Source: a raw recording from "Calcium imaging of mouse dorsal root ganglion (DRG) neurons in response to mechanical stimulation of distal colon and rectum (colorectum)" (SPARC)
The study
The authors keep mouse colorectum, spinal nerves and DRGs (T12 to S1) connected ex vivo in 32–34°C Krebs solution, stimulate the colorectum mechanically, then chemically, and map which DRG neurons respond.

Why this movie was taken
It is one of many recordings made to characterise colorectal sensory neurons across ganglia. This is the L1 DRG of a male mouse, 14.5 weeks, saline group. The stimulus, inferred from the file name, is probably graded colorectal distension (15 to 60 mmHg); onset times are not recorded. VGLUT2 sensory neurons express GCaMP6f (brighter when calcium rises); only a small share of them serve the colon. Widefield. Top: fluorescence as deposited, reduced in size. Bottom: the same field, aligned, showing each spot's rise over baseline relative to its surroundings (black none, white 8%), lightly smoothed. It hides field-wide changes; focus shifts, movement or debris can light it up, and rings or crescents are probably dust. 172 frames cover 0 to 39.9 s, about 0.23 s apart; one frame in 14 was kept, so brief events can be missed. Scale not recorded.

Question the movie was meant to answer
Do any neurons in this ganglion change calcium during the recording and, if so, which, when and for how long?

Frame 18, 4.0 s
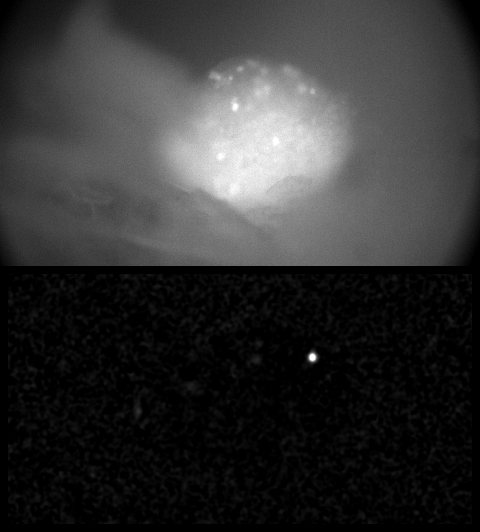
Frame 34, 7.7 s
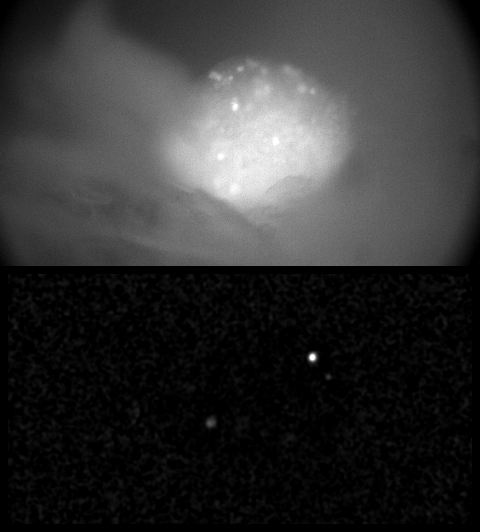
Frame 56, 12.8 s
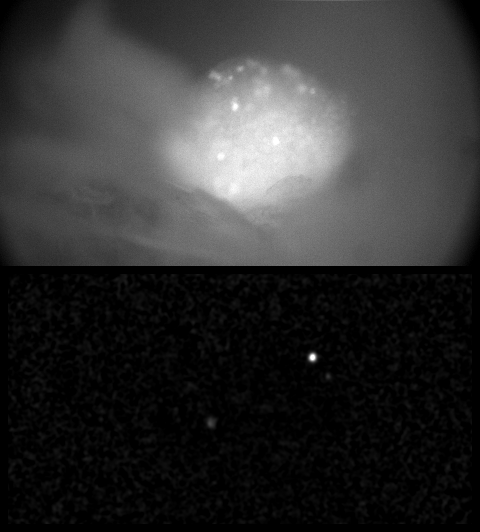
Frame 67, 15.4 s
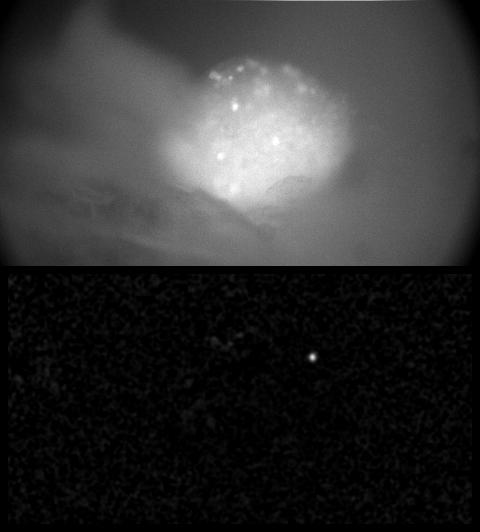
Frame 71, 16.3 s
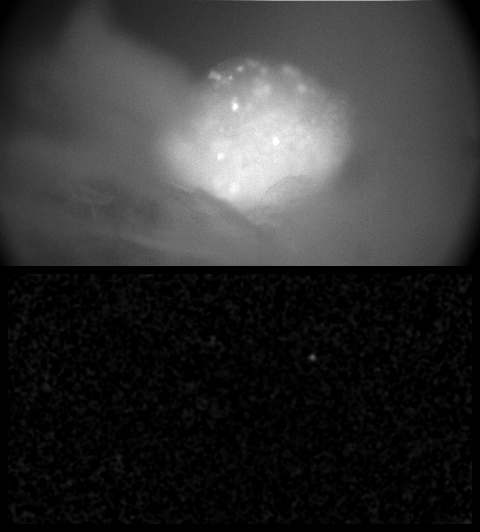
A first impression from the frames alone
Movement events may form four jolt-then-displacement pairs about 5 s apart, like the start and end of four stimulus steps. The notes treat each slow displacement (about 9.1, 15.6, 22.2, 28.7 s) as followed 1.5 s later by a jolt, but the last has no jolt after it. The 4.0 s close-up shows faint patches at the nerve-side edge and inside the ganglion, at nearly the same places as the 17.0 s jolt. If 4.0 s is the first jolt, then jolts near 4.0, 10.0-10.5, 17.0 and 23.3-23.8 s each precede a displacement by roughly 5 s (9.1, 15.6, 22.2, 28.7 s), and the series ends cleanly at 28.9 s. Inference: four pressure steps whose onset and release tug the nerve differently, consistent with graded 15 to 60 mmHg distension. This could recover a stimulus clock that was not recorded. Gut contractions or a pump cycle could also do it, the 4.0 s pattern is very faint, and the edge patch flickers weakly at other times (about 2.1 s).

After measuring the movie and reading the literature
Ganglion jolts suggest the unrecorded stimulus clock
Tiny tugs of one sensory ganglion come in four pairs about 5 seconds apart, matching the four 5-second pressure steps this laboratory applies to the gut, so approximate stimulus times can probably be read from the movement, although no pressure record is available to prove it.

Said first: the decisive test, comparison with a pressure or valve log, cannot be run here, and one inferred distension movie does not show the pattern.

When the colorectum is distended, the nerve joining it to the ganglion is pulled. The first reader proposed that small jerks in this L1 recording form four pairs marking the start and end of four pressure steps. All eight events are present. In the deposited, unaligned fluorescence, movement at the upper and nerve-side edge of the ganglion and on the nerve takes two opposite forms: jolts at 4.0, 10.5, 16.8 and 23.3 s, and displacements near 9.1, 15.6, 22.2 and 28.7 s. The doubtful first jolt is recovered by a template made only from the third and fourth (z 5.5). Pairs last 5.1-5.4 s, repeat every 6.5 s, and stop. A search free to choose start, period and duration returns this ladder, far above shuffled traces (4.57 against at most 1.65).

In two movies named as distension, one (S1) shows a complete, growing four-step staircase in the border left by the depositors' alignment, and one (L5) shows three of four steps at nearly the same frames, close to pixel rounding. Neither of two shear movies of the same mouse has the ladder, although an injected copy would be seen in both. The 2018 L1 movie lacks it too, but it is restless and the injected copy is weak there, so it decides little. One result narrows the claim: the shear movie of this same ganglion has the same jolt at 4.0 s. A single jolt is not a distension signature; the whole ladder is. A common valve opening at 4 s would explain both, but is untested.

The laboratory's paper gives 15, 30, 45 and 60 mmHg in 5-s steps, valves driven by the imaging program, and movement during distension, with shifts plotted in Fig. 3C according to its caption. I therefore judge stimulus-driven movement about 92% likely. Weak points remain: displacement sizes are not graded, the sustained shift is uneven between regions, and two further movement frames follow jolts by about 1 s. Keeping one frame in 14 may distort jolt heights, so their growth is not a pressure measurement.

The phenomenon is ordinary and in the source. What is left is practical: approximate step times for one file that has none. Against them, no spot rises with every step; a 2% response would have been found, a 1% one not. The brightest cell is active before the first step, so its signal should not be called a graded distension response on this evidence.

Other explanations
1. Reverse pairing (displacement = onset of a 1.2 s pulse). Needs events near 2.6 and 30 s; neither is present. The shift inside the 5 s intervals and the stated 5 s steps also oppose it. About 4%.
2. Spontaneous colon contractions. For: gut attached; L1 2018 moves irregularly. Against: four regular opposite-signed pairs, absent from 2 of 2 same-mouse shear movies. About 3%.
3. Pump, bath or camera cycle. Should continue after 29 s and appear in shear; it does not. About 1%.
4. Some other valve-timed stimulus, such as pulsed flow, rather than pressure. For: shear movies also move at about 4 and 26 s. Against: growing jolts and 5 s pairs. About 3%.
5. Calcium activity in marginal cells. Against: adjacent bright and dark patches, both signs, nerve tissue outside the ganglion. About 1%.
6. Processing. Present in the unaligned top panel, so our alignment did not make it. Keeping one frame in 14 could alias a fast vibration into slow beats, but not into a series that starts, grows and stops; it can distort jolt heights, so their growth is not a measurement of pressure. No averaging or projection was applied to that panel, only resizing. Under 1%.

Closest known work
Nearest: PMC7991386 (opened). Same: laboratory, stepped protocol, distension-driven DRG movement, plotted according to the Fig. 3C caption. Differs: shifts there are tens of microns; here well under one reduced pixel. What is left as new is only the step times for this one file.
PMC6513768 (opened at search terms). Same: 15, 30, 45, 60 mmHg in 5-s steps; says movement must stay within a few microns. Differs: lumbosacral ganglia; no movement trace in the passages read.
PMC6224482 (not opened; abstract). Same: numerical tracking of tissue movement in imaging. Differs: hearts; no stimulus timing stated.

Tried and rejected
- Whole-ganglion registration: slow drift and a 23.3 s spike, not the ladder.
- Focus and scale terms: follow the stronger events only, noisy.
- First PCA of the two side-by-side movies used the wrong panel layout and is discarded; replaced by border height. One run failed on a library argument.
- Fixed-slot ladder p value is circular; replaced by the free search.
- Any spot rising at all four steps: best 0.99, shifted nulls median 0.88, maximum 1.20 (p = 0.24); top three steps p = 0.20. An injected 2% rise scores 2.8, 1% scores 1.03, so 1% would be missed.
- Frame intervals of the other movies are not all stated; they are compared in frames.
- Could not be run: full-rate stack, pressure or valve log.

